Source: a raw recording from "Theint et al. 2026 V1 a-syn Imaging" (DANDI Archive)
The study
Thy1-jRGECO1a mice were injected in primary visual cortex (V1) with alpha-synuclein pre-formed fibrils, which seed aggregates, or a control solution, and imaged awake through a cranial window over the following months, as a model of early Lewy body dementia.

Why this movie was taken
It is one of many recordings of spontaneous or visually evoked activity; it was not chosen for what it shows and may be uneventful. Awake, head-fixed mouse, upper layers of V1 (depth not given), 8 months after injection; fibrils or control is not stated. jRGECO1a is a red calcium indicator that brightens in neurons and their processes when they fire; it does not report aggregates. Left: fluorescence. Right: dF/F of the same field against each pixel's 30th percentile, black 0% to white +60%; fine flickering grain is photon noise. By protocol, gratings in one of 8 directions were shown to the opposite eye for 1 s, with 3 s gray between; onsets and directions are not recorded. 59.6 s excerpt, 150 frames, each averaging 4 raw frames (10 Hz), so 0.4 s apart. Pixels 1.1 µm. Sideways motion was aligned; motion in depth remains; bleaching uncorrected.

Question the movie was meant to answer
Which neurons or processes, if any, change in brightness during grating presentation, when, and where?

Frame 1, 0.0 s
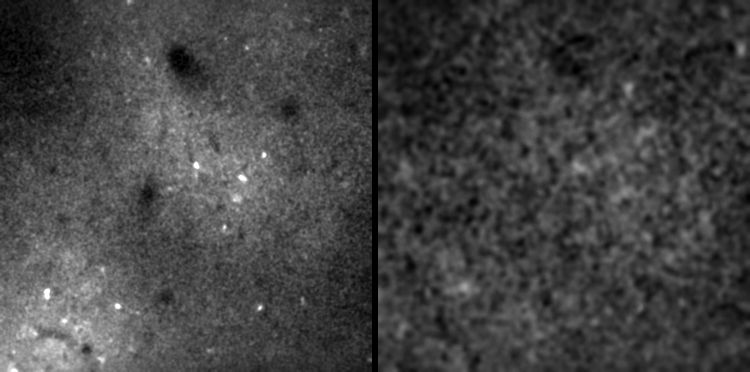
The tissue is upper-layer visual cortex in an awake mouse, where Thy1-driven jRGECO1a fills excitatory neurons, mainly pyramidal cells, along with their dendrites and axons. Spikes open voltage-gated calcium channels, and calcium also enters at active synapses. The indicator binds that calcium and brightens within a fraction of a second, then dims as pumps clear it. In mouse V1 generally, many neurons fire for only a narrow range of grating directions, so each 1 s grating should recruit a sparse set of cells, plus the neuropil carrying their shared input. The recording probes whether such responses appear here, 8 months after injection.

Few cell bodies stand out, and most of the signal is a diffuse haze of fine processes. Dark round or elongated gaps are probably blood vessels, which lack indicator and shade the tissue below. The small, very bright spots are probably the lysosomal accumulations known in Thy1-jRGECO1a mice (PMC6181368), or processes seen end-on; their resting brightness alone says nothing about firing.

The neuropil is mildly raised, about 14% above the field's low level, and one small structure at the upper-right margin stands out above it. Many processes may therefore hold some calcium already, but one frame cannot show whether this is the end of a response.

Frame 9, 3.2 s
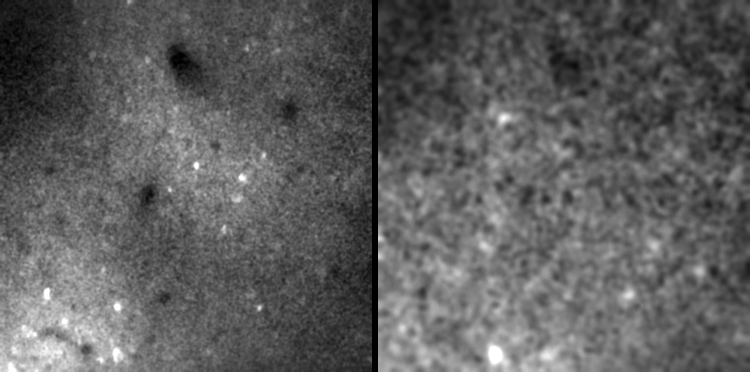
Many processes in the neuropil become active together late in this interval. The neuropil falls from its raised start to a plateau between 0.8 and 2.4 s, then rises broadly at 2.8 s to about 24% above its low level at 3.2 s, most strongly in the lower part of the field, while the large vessel gap stays dark. Diffuse brightening suits calcium entry into many axons and dendrites sharing input. A grating could drive this, as could arousal or movement, and without stimulus times I can't choose.

A scattered group of small structures lights up with it. One near the bottom edge is strongest at 3.2 s, also in the raw fluorescence, perhaps a small soma or a dendrite crossing the plane; two more in the lower right and one left of and below the upper vessel brighten at 2.8 to 3.2 s. Shared timing at separate sites suggests a co-active set rather than one lone cell.

Several persistent bright spots lose about a fifth of their contrast at 3.2 s, so the plane probably slips slightly during the rise and may exaggerate part of it. At 2.8 s those spots are still sharp, so the onset itself is better explained by calcium.

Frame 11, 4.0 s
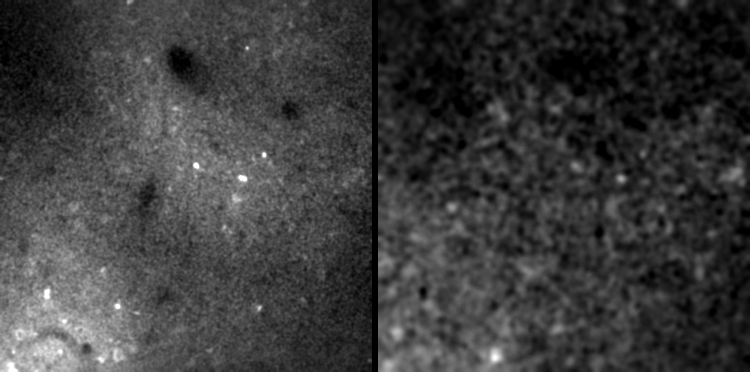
The broad neuropil activity declines here. The signal is still raised at 3.6 s, then falls by 4.0 s to about 6 to 8% above its low level in the upper field and 17% around the lower bright patch. The high phase lasted about 1.2 s, which would suit a brief shared drive such as a 1 s grating, though a bout of arousal could look the same. In V1 of other Thy1-jRGECO1a mice, fluorescence halves within about 0.11 to 0.18 s after the last response peak (PMC6181368), so calcium clearance as input stops could easily produce a fall over 0.4 s.

The bottom-edge structure stays bright through 3.6 to 4.0 s while its surroundings dim, which resembles a calcium transient still decaying, or renewed spikes. The other members of the group left of the vessel and in the lower right fade over the same frames.

Persistent bright spots are still blurred at 3.6 s and partly recover by 4.0 s. The tissue has probably moved in depth and is settling back, so movement remains a contributor to both the size of the rise and the start of this fall.

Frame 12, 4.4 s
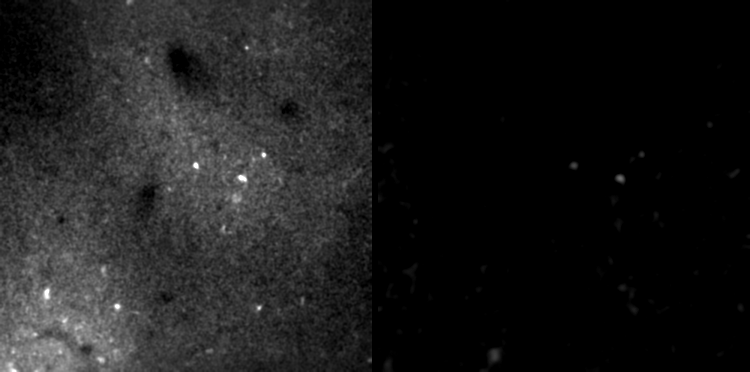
Calcium probably drops across the neuropil together here, ending the episode. Between 4.0 and 4.4 s the field goes from about 11% above its low level to 7% below it, so dF/F turns almost black everywhere at once. Such uniformity doesn't require movement: in mouse V1 neuropil, activity is strongly correlated over at least 200 µm (PMC5519560), and jRGECO1a in Thy1 mice can halve within 0.2 s (PMC6181368). The undershoot suggests that ongoing activity is briefly suppressed after the rise. A slow blood-volume change fits poorly with so abrupt a fall.

The persistent bright spots are the best check, because indicator deposits shouldn't follow calcium but should dim if the plane shifts. They are back at their usual contrast at 4.4 s while the haze around them is lower. The upper vessel shadow does look larger and a small gap left of centre darker, so a slight shift remains possible, but loss of focus is not the main cause.

The bottom-edge structure is still weakly raised and continues to fade, as a decaying transient would.

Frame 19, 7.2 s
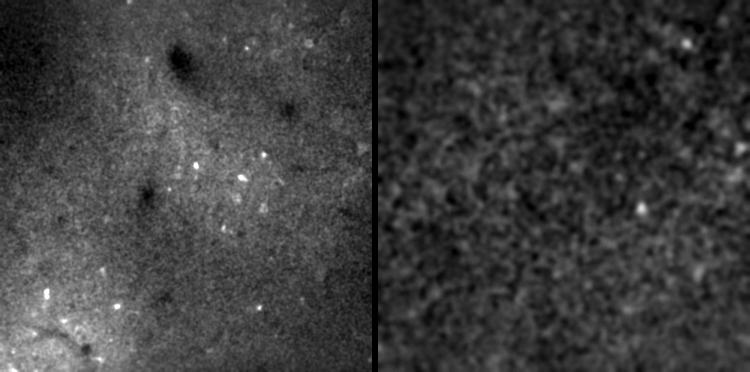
A few small neuronal structures probably fire at separate times here, while the neuropil rises and falls as a whole. The bottom-edge structure has nearly faded by 4.8 s, then brightens again at 5.2 and 5.6 s and is gone by 6.4 s, so it shows a second event rather than one long decay. The structure left of and below the upper vessel rises with it at 5.2 s, as both did at 3.2 s. A small structure in the upper right lights up at 5.6 and 6.0 s and again at 7.2 s. It has a bright ring in raw fluorescence, as a small soma with an indicator-poor nucleus would. A second ring-shaped soma nearer the top edge lights up sharply at 6.0 s. Another structure, just right of the central cluster, appears diffusely at 6.8 s and sharply at 7.2 s.

Across the field, dF/F recovers after 4.8 s, drops at 6.4 s and returns by 6.8 s. The persistent bright spots keep their contrast through this drop, so shared changes in neuropil calcium explain it better than depth movement does. The bottom structure stays dim at 7.2 s despite a bright background, so field-wide brightening cannot explain the separate events. None can be tied to a grating.

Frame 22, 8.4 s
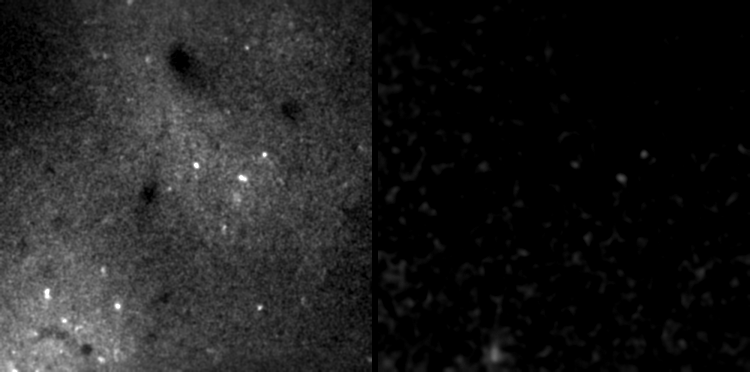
The shared neuropil activity ends again, and calcium clearance without renewed input probably accounts for it. dF/F falls stepwise through 7.6 and 8.0 s until the neuropil is at or just below its low level almost everywhere by 8.4 s. The persistent central spots keep their contrast, the upper vessel shadow keeps its usual extent, and the small gap left of centre doesn't darken, so the plane has probably not shifted. A stepwise fall over about 1 s is slower than jRGECO1a's own decay, so it would follow input that wanes gradually. It comes 4 s after the fall at 4.4 s, which matches the trial period, yet two falls, with another at 6.4 s, don't establish a stimulus link.

The structure right of the central cluster is diffuse at 7.6 s and gone by 8.0 s; the ring-shaped soma in the upper right stays raised over 7.6 to 8.0 s and is lost by 8.4 s. Both suit decaying transients in single cells. The bottom-edge structure instead brightens at 8.4 s as its surroundings darken, possibly a new calcium event in that cell or dendrite.

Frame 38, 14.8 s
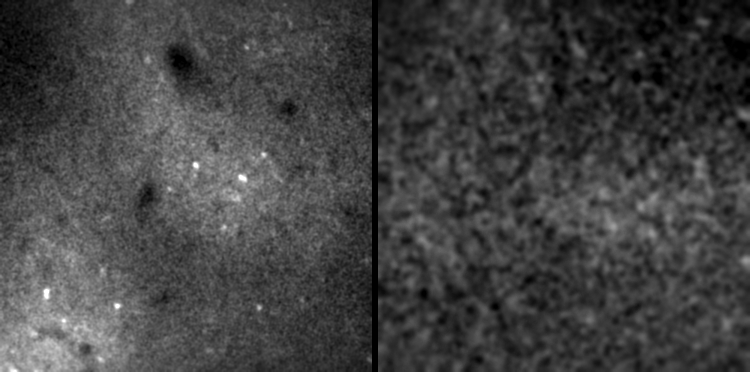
A few small neuronal structures probably fire repeatedly, against a neuropil signal that swings up and down as a whole. The structure just right of the central cluster lights up for more than a second, from 10.0 to 11.2 s, and again at the same place from 13.6 to 14.4 s, but is absent at 12.8 s and indistinct at 14.8 s. The structure left of and below the upper vessel is active in the same two bouts, and the bottom-edge structure joins them, at 10.0 to 11.6 s and 13.6 to 14.0 s. Near the top edge, a ring-shaped soma brightens at 14.4 s. Transients that outlast jRGECO1a's decay point to repeated spikes, and the shared timing to a common drive.

The whole field bottoms out near 8.8 s and again at 12.4 s, about 10% below its low level, while the persistent bright spots stay sharp. These troughs are probably real drops in shared neuropil calcium, close to 4 s apart.

By 14.8 s the neuropil brightens broadly, most in a band around and right of the central cluster, which could be shared input. Some persistent bright spots begin to blur, however, so depth movement may contribute to this last rise. Nothing here identifies a grating response.

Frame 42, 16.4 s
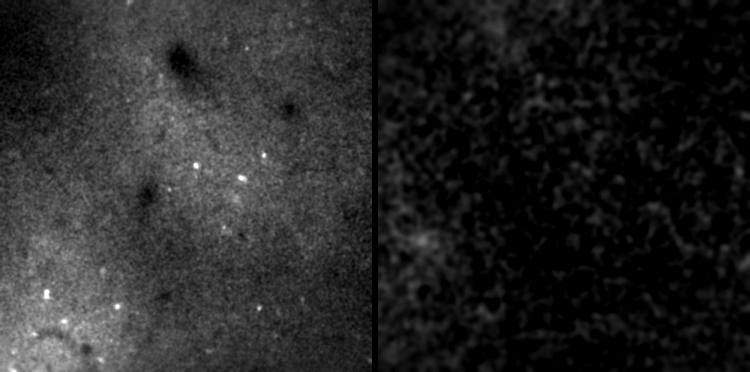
A patch of neuropil just above the lower bright patch probably becomes active around 15.6 s. It isn't distinct at 15.2 s, rises to about 11% above its surroundings at 15.6 s, persists at 16.0 s as the surrounding tissue darkens, and is still faintly raised at 16.4 s. Its diffuse outline suggests a cluster of axons and dendrites, or a cell body just out of focus, rather than one sharply focused soma. The slow fade, longer than jRGECO1a alone would need, suggests continuing input. Caution is needed, because the persistent spots lose focus during this interval, most at 16.0 s and also in the lower patch itself, so the patch could partly be different tissue coming into view.

The band near the central cluster leaves a weak remnant at 15.2 s, when the field as a whole falls, and is lost by 15.6 s. That modestly favours real local activity there at 14.8 s.

The drop at 15.2 s, the rebound at 15.6 s and the fall at 16.0 s all coincide with blurred spots, so depth movement probably shapes them. By 16.4 s the spots are sharp again and the neuropil is low, about 4 s after its last trough. The patch could reflect a grating or spontaneous input.

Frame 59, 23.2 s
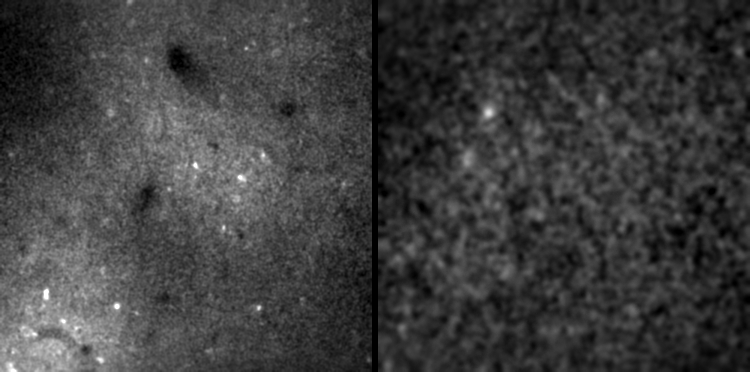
A few small neuronal structures probably fire at different times, without a clear recruitment of the wider network. The neuropil stays low from 16.8 to 19.2 s. A small structure at the upper-right margin then lights up at 19.6 s, also in raw fluorescence, peaks at 20.4 s at about twice its resting level, and is weaker at 20.8 s after the surrounding neuropil has dimmed. That course suits repeated spikes and then calcium clearing from one active cell or dendrite. It lies about 60 µm from the ring-shaped soma active in the upper right at 5.6 and 7.2 s, so it is a different structure, at the place already raised in the first frame. Its onset coincides with a modest neuropil rise at 19.6 s, 4 s after the one at 15.6 s.

Another spot, beside the upper vessel shadow, is active at 20.8 and 21.2 s, and one near the lower bright patch at 22.0 s.

Left of and below the upper vessel, a structure is briefly raised at 21.6 s and again from 22.8 s, sharp by 23.2 s, with a weaker neighbour below it. The neuropil rises broadly at 23.2 s while the persistent bright spots stay in focus, so shared input is the likelier cause. No response can yet be assigned to a grating.

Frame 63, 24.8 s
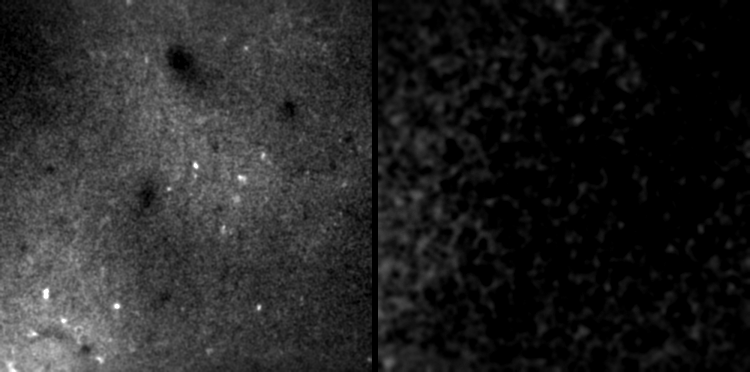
A single small neuron or dendrite left of the upper vessel probably completes a calcium transient here. It is sharp at 23.2 s, weaker at 23.6 s even though the neuropil around it rises, and lost by 24.0 s while that neuropil is still raised. Fading against its surroundings suits calcium clearance better than a field-wide shift, though local loss of focus remains possible.

The neuropil peaks broadly around 23.6 s, about 15% above its low level, stays raised at 24.0 s, then falls by 24.4 s to about its low level across the centre and right, while the left margin keeps a weak elevation through 24.8 s. A fall that is later on the left suggests that local populations release their calcium at different times. The persistent spots soften only slightly at 24.0 s and are sharp at 24.8 s, so a large tilt or shift of the tissue is not needed.

Similar falls came near 4.4, 8.4, 12.4, 16.4 and 20.8 s, and rises near 3.2, 7.2, 15.6, 19.6 and 23.6 s. That spacing of about 4 s makes trial-linked input plausible, although extra dips at 6.4 and 15.2 s don't fit, and arousal or movement triggered by the stimulus would keep the same rhythm.

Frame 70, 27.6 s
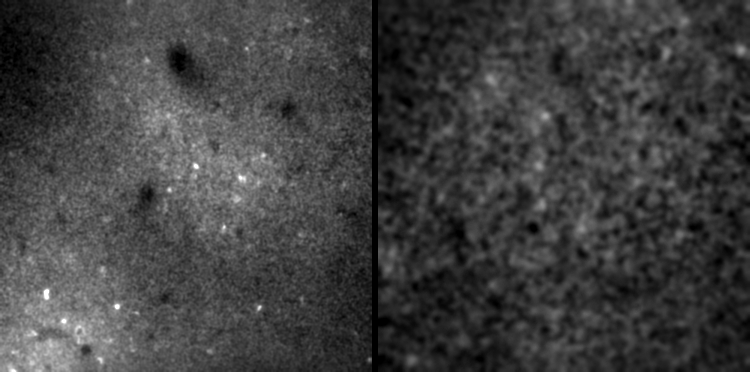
Two small neuronal structures probably fire together early in this interval, while the wider network stays quiet. At 25.2 s one lights up sharply just above the lower bright patch, also in raw fluorescence, and a fainter one lights up toward the right margin. Both are weaker at 25.6 s and gone by 26.4 s, a fast rise and slower fade that suits calcium clearing from a soma or dendrite. A separate structure nearer the left margin is bright only at 26.8 s, when the neuropil around it is near or below baseline, so a field-wide shift doesn't easily explain it.

The neuropil falls almost to black at 26.4 s, then recovers and rises broadly by 27.6 s, most in the upper and central field, with a few brighter spots between the upper vessel and central cluster. The persistent spots stay in focus through both the dip and the rise, so shared calcium changes in many processes are the simplest reading. This rise follows the one at 23.2 to 23.6 s by about 4 s, keeping a trial-linked drive plausible. The 26.4 s dip falls between trial-spaced falls, so some swings in neuropil activity are probably spontaneous or tied to behaviour.

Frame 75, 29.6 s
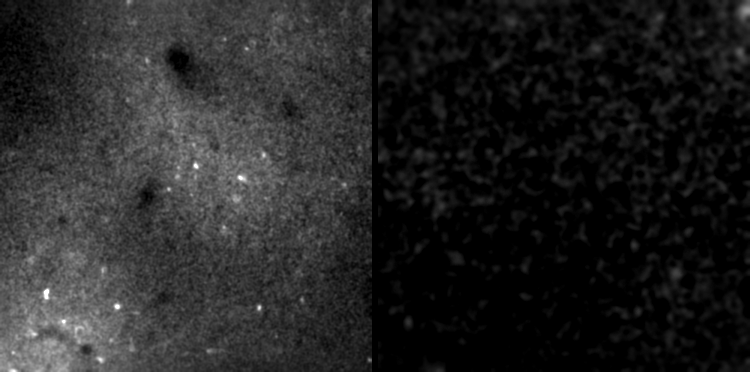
A small neuron or dendrite at the upper-right margin fires most strongly here, as the broad neuropil signal declines. It is raised at 27.6 s, peaks at 28.4 s at nearly twice its resting level, also in raw fluorescence, and fades through 29.2 s. It is the structure active at 19.6 to 20.8 s, and its onset is again close to a broad neuropil rise, two trial lengths later. Inside the central cluster, beside its brightest spot, another structure lights up at 28.0 s and weakens through 28.8 s; it lies about 30 µm from the one that fired right of the cluster at 10.8 and 13.6 s, so it is a different process or cell. At 28.4 s two compact spots appear between the upper vessel and the smaller gap to its right. One is still raised at 28.8 s and faint by 29.2 s, while the other is lost by 28.8 s. Fast rises with slower fades suit jRGECO1a calcium transients.

The neuropil dims over about 2 s, first in the left and lower field and last in the upper right. Persistent bright spots remain sharp to the end, so waning input and calcium clearance are the likelier cause. The low point recurs roughly 4 to 5 s after the fall at 24.4 to 24.8 s, leaving a trial link plausible but unproven.

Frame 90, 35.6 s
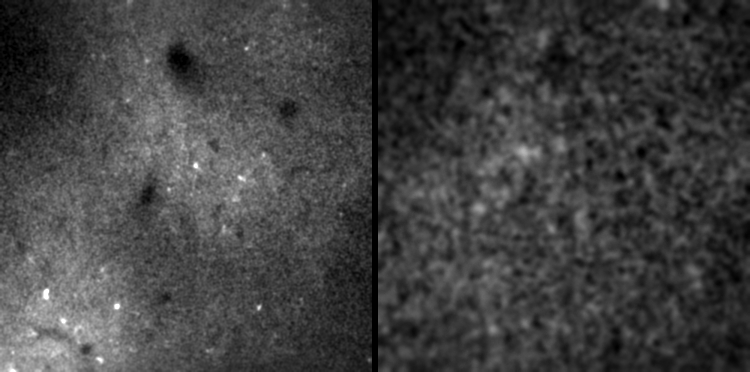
Many axons and dendrites probably become active together at the end of this interval, after a long quiet spell. The neuropil recovers only weakly by 31.6 s, falls again by 32.8 s, lifts for a single frame at 33.2 s and otherwise stays mostly at or below baseline through 34.8 s. It starts to rise at 35.2 s, and by 35.6 s it is broadly brighter, most in a band between the upper vessel and the gap left of centre. Two compact spots stand out there, perhaps small somata or dendrites. Persistent bright spots keep nearly their usual contrast, so shared calcium entry explains this better than a change of plane, though arousal could supply it as well as a grating.

The structure in the upper-right corner fades from 29.6 to 30.4 s as the neuropil around it rises slightly, which suits calcium clearance. A spot beside the upper vessel shadow, at the place active at 20.8 s, is bright at 31.2 s. Another, beside the lower bright patch, is distinct only at 34.4 s.

Raised neuropil near 23.6, 27.6, 31.6 and 35.6 s strengthens a trial link, although stimulus-triggered arousal or movement would follow the same rhythm.

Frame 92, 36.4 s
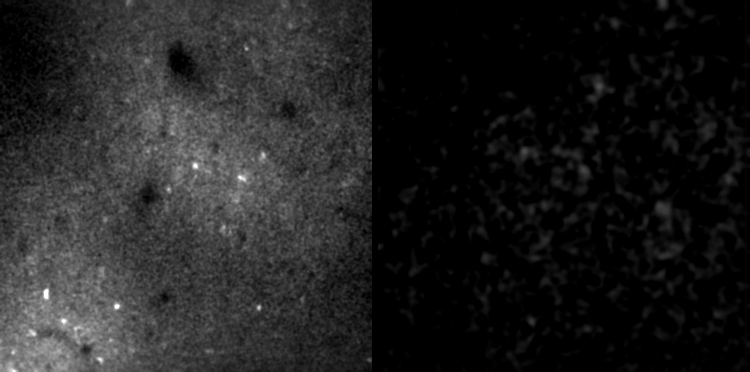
The shared activity in the neuropil probably ends here as its input stops. dF/F drops across the field by 36.0 s, and the band between the upper vessel and the gap left of centre loses most of its advantage over its surroundings. By 36.4 s the left and upper field are almost black while weak elevation remains in the centre and right. A fall of this kind over 0.8 s is well within jRGECO1a's decay, and persistent bright spots soften only slightly, so depth movement adds little at most. At 24.8 s it was the left side that stayed raised, so the last processes to quieten differ from one episode to the next.

Of the two compact structures in the band, the lower is lost by 36.0 s, while the upper fades but remains faintly raised at 36.4 s against darker surroundings, as a decaying transient in a soma or dendrite would.

The fall continues the roughly 4 s rhythm, which still cannot separate grating-driven input from arousal or movement triggered by the stimulus.

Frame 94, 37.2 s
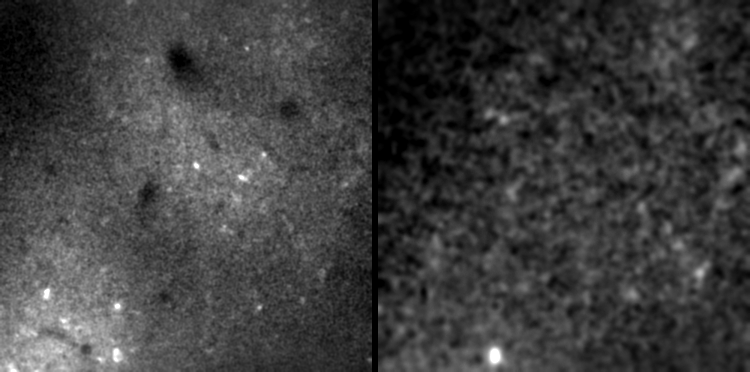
A small soma or dendrite near the bottom edge probably fires strongly here, and the group that fired with it at 3.2 s fires with it again. It is faintly raised at 36.8 s and by 37.2 s is the brightest thing in the dF/F, about 80% above its surroundings, with a new compact spot in the raw fluorescence. It lies at the same place as the structure active in the first 14 s. Two structures in the lower right and the one left of and below the upper vessel, all co-active with it at 2.8 to 3.2 s, brighten in the same two frames, and the close neighbour active at 23.2 s rises weakly. Neighbouring tissue is only mildly raised, so a field-wide brightening cannot explain this. A recurring combination of separate sites suggests cells sharing input.

The neuropil recovers on the right first, then by 37.2 s on the left, reversing the lopsided fall. Persistent bright spots lose about a tenth of their contrast, so the tissue may have begun to move in depth. This rebound comes about 1.6 s after the 35.6 s rise, too soon for the roughly 4 s rhythm, which makes it more likely to be spontaneous or tied to behaviour.

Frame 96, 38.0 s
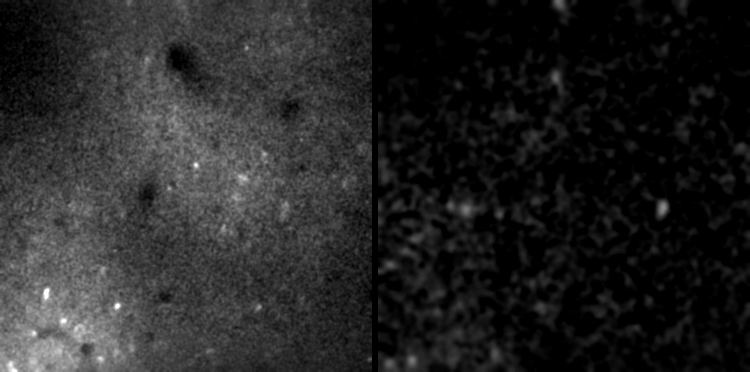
The bottom-edge structure ends its bright event here. Brightest at 37.2 s, it drops by more than half at 37.6 s and is nearly gone by 38.0 s, a course that jRGECO1a's decay alone could produce. A diffuse neuropil patch near the left margin rises at 37.6 s.

By 38.0 s a different small structure stands out to the right of the central cluster, in dF/F and raw fluorescence, while its surroundings go nearly black. It lies about 23 µm beyond the structure active at 10.8 and 13.6 s, which stays dark, so it is a separate neuron or dendrite. A field-wide shift cannot brighten it, but local refocusing could.

The tissue does move in depth here: most persistent central spots blur at 38.0 s, among the clearest losses of focus so far. The field-wide collapse may therefore mix calcium clearance with a change of plane, and the new structure may be one that this plane happens to cut. Coming about 1.6 s after the previous fall, the collapse breaks the 4 s rhythm. With movement this evident, the extra rise and fall may belong to a behavioural bout rather than count against a trial link.

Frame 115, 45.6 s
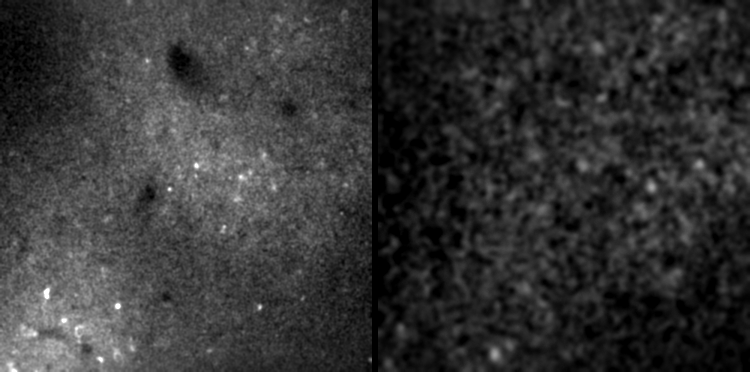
A scattered set of small structures fires early in this interval, ahead of a modest shared rise. At 38.8 s, against neuropil still low, the upper-right margin structure lights up again together with spots beside the upper vessel shadow and between it and the smaller gap, and a diffuse one nearer the left margin. The vessel-side spot stays raised through 40.0 s. Focus is back to normal at 38.8 s, having been worst at 38.4 s, so some of this could be the plane returning.

Many axons and dendrites then become active together at 39.2 s and again at 45.2 to 45.6 s, with a quieter network between. The neuropil is near baseline at 40.4 s, recovers weakly on the right by 43.2 s, rises a little at 44.0 s, then falls almost uniformly at 44.4 s before rebounding. Persistent bright spots stay sharp at 44.4 s, so loss of focus doesn't explain this fall. A shared drop in neuropil calcium does, since V1 neuropil is highly correlated over at least 200 µm in other work (PMC5519560).

At 45.6 s the bottom-edge structure brightens again, as do two small spots right of the central cluster, near but not at the structure active at 38.0 s.

Falls by 40.4 and 44.4 s continue the roughly 4 s series; arousal or movement triggered by the stimulus remains an alternative.

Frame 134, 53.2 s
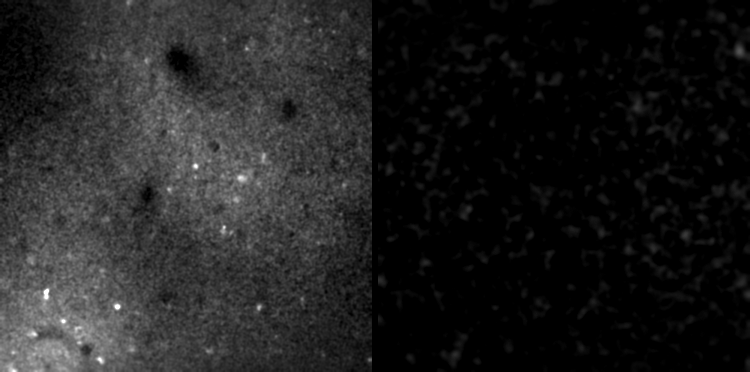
Shared neuropil activity drops sharply and then builds to its strongest rise in this interval, with several small cells firing around it. A ring-shaped soma near the top edge, last bright at 14.4 s, is active from 46.0 to 46.8 s while the neuropil around it falls, so a field-wide change cannot explain it. The neuropil reaches its lowest point of the recording so far at 48.4 s, about 11% below its low level, with the bright spots sharp; this fits the 4 s series, as the fall by 46.8 s does not.

A spot just above the gap left of centre is sharp at 49.6 s. At 50.4 s the bottom-edge group, including the lower-right structures and the one left of the upper vessel, brightens together again. The neuropil peaks at 50.8 s, strongest in the lower left, where a streak could be a dendrite. Persistent spots blur at 50.8 s only, so movement may exaggerate this peak.

Near the bottom edge, about 50 µm from the earlier structure, another cell or dendrite peaks at 51.6 s. The upper-right margin structure starts at 51.6 s, peaks at 52.4 s and is still raised at 53.2 s, while the neuropil has gone dark. At 52.0 s a close pair stands out nearer the left margin, perhaps two sides of one small soma. Each favours local calcium over a field-wide shift.

